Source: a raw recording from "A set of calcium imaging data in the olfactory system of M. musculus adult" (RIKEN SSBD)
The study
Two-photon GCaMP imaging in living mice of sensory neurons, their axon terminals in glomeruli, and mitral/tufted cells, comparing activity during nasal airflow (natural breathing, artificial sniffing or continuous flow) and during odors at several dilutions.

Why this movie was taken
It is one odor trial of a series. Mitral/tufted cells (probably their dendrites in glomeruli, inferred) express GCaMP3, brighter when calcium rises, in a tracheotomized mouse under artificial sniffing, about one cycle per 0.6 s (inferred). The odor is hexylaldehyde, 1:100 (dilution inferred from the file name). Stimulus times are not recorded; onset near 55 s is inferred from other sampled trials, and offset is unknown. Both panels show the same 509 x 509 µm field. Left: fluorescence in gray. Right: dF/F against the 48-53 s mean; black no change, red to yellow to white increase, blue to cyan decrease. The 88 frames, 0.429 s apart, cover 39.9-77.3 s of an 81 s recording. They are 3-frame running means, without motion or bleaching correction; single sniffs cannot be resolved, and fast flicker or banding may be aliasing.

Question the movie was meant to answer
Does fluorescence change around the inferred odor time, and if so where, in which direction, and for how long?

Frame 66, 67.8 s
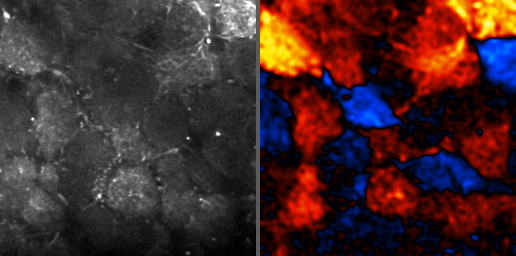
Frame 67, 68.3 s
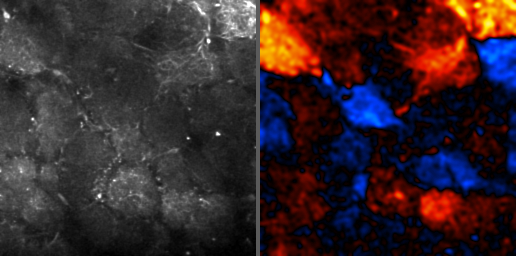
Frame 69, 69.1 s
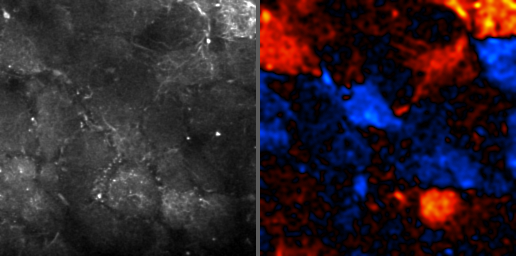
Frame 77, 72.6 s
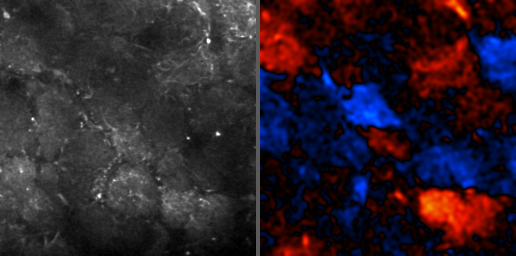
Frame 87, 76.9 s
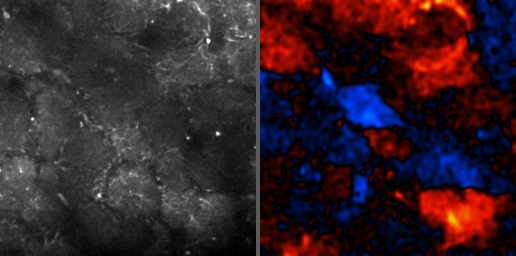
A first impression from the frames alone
Strong, sustained off-response in a glomerulus barely excited at onset. Seen: this territory is near reference at onset and mildly suppressed during the response. It turns positive at 67.8 s, as excited territories fall together, climbs to about 45-48% by 69.6-71.3 s and is still about 30% at the end (values from the notes). Raw fluorescence brightens within the same border. Inference: its tufts signal the end of odor. A rise lasting over 9 s is long for one rebound burst, so restored airflow drive, slow release from inhibition, or residual odor at a lower concentration are better candidates.

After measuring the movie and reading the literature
A glomerulus that lights up when odor ends
In three of three recordings from one mouse, one odor-processing unit of the olfactory bulb stays almost silent while the odor response lasts, then brightens by about 45% as that response ends and is still bright when the movie stops about nine seconds later; why it does so is untested.

The tests that would fix the cause cannot be run here: no movie varies pulse length, dilution or valve, and none shows sensory terminals. What follows separates what is seen from what is guessed.

Seen: most glomeruli in this field brighten near 55 s, and many stay bright until about 67 s. One unit, below the compact early responder, does the reverse. During the response it shows no clear excitation of its own; its +0.12 at onset shrinks from the border inward, as spill from neighbours would. It then sits 4-6% below reference. As excited glomeruli fall, it climbs from -0.06 at 67.4 s to +0.46 at 70.0 s and is still +0.30 at the end. The same unit does this in 3 of 3 trials, with peaks of 0.46, 0.48 and 0.45. It is 1 of 34 segmented territories to rise at that moment. Drift, focus, display scaling and spill do not explain it; three-frame averaging can only blur its timing. The excerpt cuts it off, so its full length is unknown. All three trials come from one field in one animal. The larger late patch includes a second unit, on the right, that was excited at onset and rises again later.

Inferred: two accounts are about equally likely, near 40% each. Residual odor could excite this unit at low concentration while the full pulse silences it. The 45% overshoot, slow decay and known non-monotonic M/T glomeruli (PMC11908152) fit. But several well-excited glomeruli are near baseline within 1-2 s, and top right is below it by the end, so this unit would have to be very sensitive. It also shows no onset transient. I had argued that trials with deeper suppression recover later; checked across five late-rising territories, this held in one and ran the other way in four, so that support is withdrawn, as is any general staggered re-entry.

The alternative is a circuit after-response with the odor gone. Seconds-long M/T glomerular OFF responses are already published and ascribed to release from inhibition (PMC13066794). Against it, 5 of 6 suppressed territories do not rise at offset, and the post-odor map resembles the odor map rather than inverting it. Airflow change at valve closing and a fixed delay from onset remain possible.

The first reader's observation is confirmed. Its reading, that the tufts signal the end of odor, is only partly supported: timing fits, cause is open. Off-responding glomeruli are known; this is a clean, repeatable single case. The source text was unavailable, so whether the authors describe it is unknown.

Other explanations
1. Circuit after-response (release from inhibition or slow network recovery, odor gone): about 40%, not separable from the leader. For: M/T glomerular OFF responses lasting seconds are published and ascribed to release from inhibition (PMC13066794). Against: 5 of 6 suppressed territories do not rise at offset; ON and post-odor maps correlate positively, r 0.48-0.59 in 3 of 3 movies, not inverted as in that paper.
2. Valve or airflow change at odor end acting on mechanosensitive input: about 10%. No blank exists. Against: 1 of 34 territories, slow decay, no similar transient at onset.
3. Fixed delay from onset rather than offset: about 7%. Not tested; pulse length never varied. It does coincide with the collapse of the sustained responses in 3 of 3.
4. Motion, focus, spill, scaling: about 2%.
Simple restored airflow drive alone predicts a return to baseline, not +45%, so is weak by itself. A lone rebound burst is disfavoured by the duration, but slow GCaMP3 or repeated firing was not separated.

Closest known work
Nearest: PMC13066794 (opened passages): M/T dendritic glomeruli in awake mice, distinct glomeruli at odor onset and offset, OFF activity lasting seconds. Same: seconds-long M/T glomerular OFF response. Differs: GCaMP6f, awake, other odors, 5 s pulses checked by PID, inverted population map. Left as new: only a single-glomerulus instance in a tracheotomized mouse with hexylaldehyde, isolated among 34 territories and without map inversion.
PMC11908152 (opened passages): M/T glomeruli whose response falls at higher concentration (362) or is suppressed (125). Differs: steady concentrations; passages read show nothing on offset.
PMC3578271 (opened passages): juxtaglomerular OFF cells whose latency follows pulse length. Differs: interneurons, transient; has the duration test missing here.
PMC6397952 (opened passages): M/T units responding to concentration decrements. Differs: spikes, per sniff.
PMC8059884 (opened passages): M/T suppression usually mirrored in glutamate input; favours an input-side origin of suppression.
PMC3610170 (opened passages): apparent offset responses from sniff bursts; unlikely if sniffing is artificial, as the metadata infer.
PMC7198493 (opened passages): depolarization silencing of sensory neurons, in OMP knockouts.

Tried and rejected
Rejected as causes: motion and focus, repeated frames and saturation, color scaling, spill for the offset rise, chance placement. Rejected as readings: one spreading territory; field-wide inversion; my own earlier argument that recovery delay follows in-trial suppression, which held in 1 of 5 late-rising territories; staggered re-entry as a general rule. Not runnable: pulse length, blank valve, dilution series, sensory terminals.

